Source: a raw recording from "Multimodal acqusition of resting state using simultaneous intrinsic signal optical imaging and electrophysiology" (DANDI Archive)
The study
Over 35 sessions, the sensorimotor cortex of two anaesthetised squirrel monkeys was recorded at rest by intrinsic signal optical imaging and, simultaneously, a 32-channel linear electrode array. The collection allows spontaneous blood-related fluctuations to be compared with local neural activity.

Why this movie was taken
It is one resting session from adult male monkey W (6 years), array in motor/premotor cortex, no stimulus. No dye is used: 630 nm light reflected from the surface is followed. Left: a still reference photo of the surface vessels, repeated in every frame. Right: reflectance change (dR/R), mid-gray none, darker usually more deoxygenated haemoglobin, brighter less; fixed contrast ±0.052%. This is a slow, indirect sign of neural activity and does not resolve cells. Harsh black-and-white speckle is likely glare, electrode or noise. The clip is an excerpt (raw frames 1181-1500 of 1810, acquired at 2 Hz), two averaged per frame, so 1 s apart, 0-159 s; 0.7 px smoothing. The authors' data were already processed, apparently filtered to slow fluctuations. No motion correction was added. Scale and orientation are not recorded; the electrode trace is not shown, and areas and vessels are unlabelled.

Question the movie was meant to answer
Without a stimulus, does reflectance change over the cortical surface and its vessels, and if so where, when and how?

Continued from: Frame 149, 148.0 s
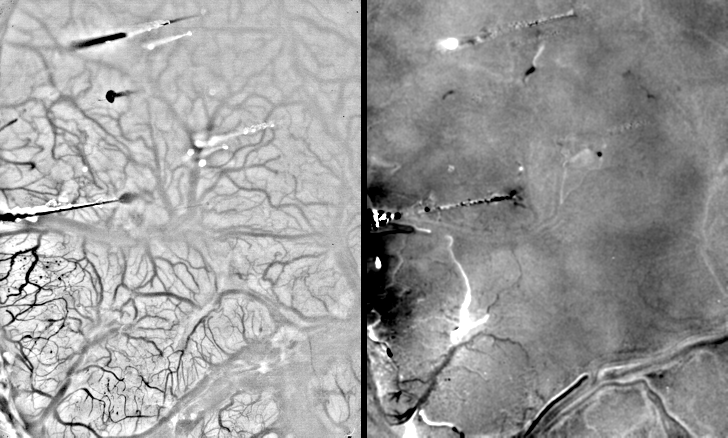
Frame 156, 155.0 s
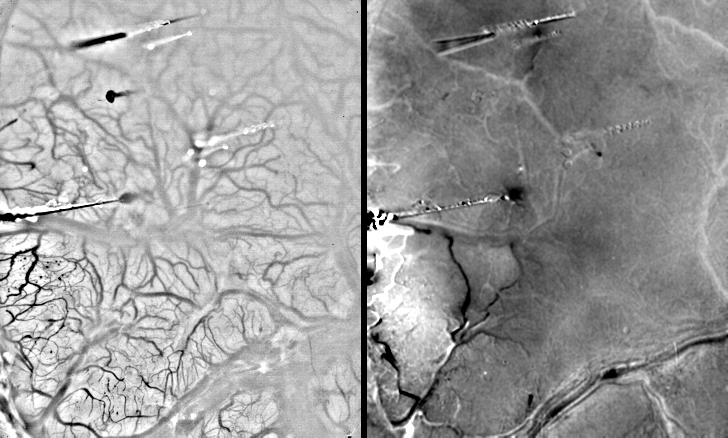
The patch is rapidly resupplied from a moderate deficit, deepest at its outer edge, and the vessels beside it change in sequence. Its twigs turn bright by 152 s while the tissue around them is still dark; the tissue then lightens and is strongly bright by 155 s. Twigs leading tissue favours arteriolar inflow here.

The large vessel darkens slightly from 149-150 s. Darkness then enters the upper branch at that end, moves toward the junction and fills the branch by 155 s. A dilation spreading along a feeding artery would explain both the dark branch and the brightening patch. As the branch loses its brightness, the upper trunk gains it, and the bright segment shifts downward until only a short length remains bright below the junction. This continuity weakens my view of branch and trunk as separate vessels: fresher, then more deoxygenated blood could be passing through both, which would favour a draining path instead.

The far-edge vessel and others near the upper shaft brighten by 154-155 s, suggesting a wider vascular drive, although shaft contrast again changes, so movement may contribute.

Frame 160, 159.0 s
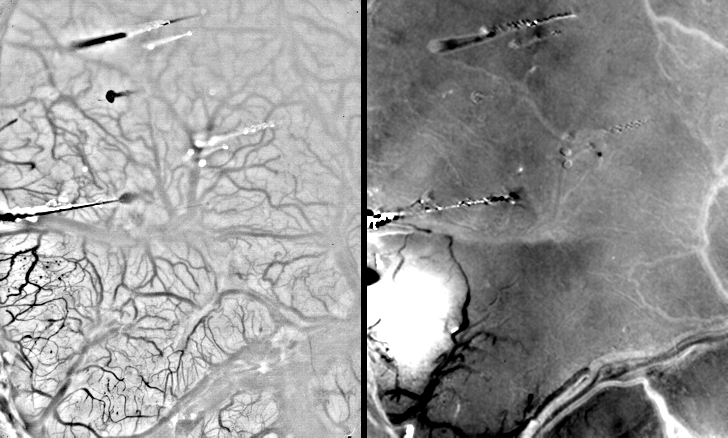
The patch again rises into a surplus beyond the display range while the territory across the trunk starts to fall into deficit. The overshoot spreads from the patch's middle between 156 and 158 s, so inflow probably exceeds consumption, by an amount the display hides. The upper branch stays dark, then thins at its large-vessel end by 159 s. The thin side branch also loses its darkness from that end. Recovery thus follows the direction of the earlier darkening, favouring dilation then relaxation travelling along feeding arteries. Upper-patch twigs turn from bright to dark beside well-oxygenated tissue, which fits dilated arterioles better than venules.

The lower trunk darkens from its lower end toward the junction, and its side branches follow by 157-159 s. This weakens my 155 s idea of blood passing from branch through trunk, though venous pooling remains possible.

The large vessel lightens while tissue along one side darkens, as does tissue beyond the large lower vessel. Without stimulation, reflectance thus changes regionally and irregularly, with swings that are large for this field but only around 0.05% in size; neural origin cannot be judged without the electrode trace.

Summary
In this cortex, arteries supply oxygen that neurons and glia consume, and veins carry away deoxygenated blood. At 630 nm, reflectance follows that balance and blood volume. Without a stimulus, one patch of tissue swung repeatedly around its own average, probably between relative oxygen deficit and surplus; the changes are around 0.05%, so "deficit" need not mean hypoxia. It was dark at 0, 28 and 40 s, and bright near 15, 34 and 51-61 s. The swings then grew: deep trough at 66-75 s, saturating surplus at 79-91 s, troughs at 97-104 and 111-116 s, surplus at 119-126 s. After smaller swings (dark at 137 s, bright at 142 s, dark at its outer edge at 148 s) surplus returned by 156-159 s. From about 65 s the territory across the trunk did the opposite (correlation about -0.9). Vessels beside the patch flipped sign within seconds, sometimes leading and sometimes lagging the tissue. Most central parenchyma changed little, while distant vessels changed with their own timing. I never settled which vessels are arteries or veins. The upper branch opposed the patch in some episodes (100-126 and 150-159 s) but not at 58-62 or 87-92 s. The lower trunk contains at least two parallel strands, at times of opposite sign, and broadly follows the territory across it rather than the patch.

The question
Yes, reflectance changes without a stimulus, and the movie shows clearly where and when. The strongest changes are in the patch, the territory across the trunk and their vessels (0, 40, 81, 114, 159 s). Weaker ones involve the large, central and far-edge vessels; the far-edge vessel is bright at 81 and 159 s but dark at 117 s. The patch's main surpluses recur irregularly, about 20-40 s apart. How is answered only partly: one wavelength cannot separate oxygenation from blood volume, saturation hides peaks, and filtering may shape the rhythm. The average over the field stays near zero throughout, as if a common signal had been removed, so a swing shared by the whole cortex would not be seen. A small shift-like component is shared between regions, but accounts for only a few per cent of the fine contrast. Neural origin is not answered, because the electrode trace is absent.

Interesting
1. Neighbouring territories often swing oppositely (73, 81, 100, 121 s). They might compete for shared inflow, or have independent oscillators. Removing a common signal can create or enlarge negative correlations [PMC4923135], though here opposition is concentrated in this territory and a few others while much of the field is nearly uncorrelated with the patch, so removal alone is unlikely to explain it. I am confident of the opposition as displayed, unsure of its true size and cause. Test with the data before any common signal is removed, and with laser speckle flow imaging.

2. Sign changes travel along the upper branch, but not in one fixed direction: outward from the junction at 35-39 s, toward it at 84-91 and 149-155 s. This could be dilation conducted along the vessel wall, or passing blood of different oxygenation. In anaesthetised rats slow vasomotion can run as a travelling wave along surface arteries, largely independent of neural activity [PMC12715225], but near 0.1 Hz, faster than the patch's rhythm here. I am moderately confident of the progression and favour dilation only weakly. Test by measuring diameter and red-cell velocity with two-photon imaging.

3. The patch's swings are over four times those of central parenchyma, and are largest between 65 and 130 s. Local supply could be unstable or marginal, or neural activity bursting there. Exposure or focus could also contribute, since swings tend to be larger where the reference image shows surface vessels most sharply. I am confident of the difference, not the reason. Test with multi-wavelength imaging, tissue oxygen probes, and electrodes inside and outside the patch.

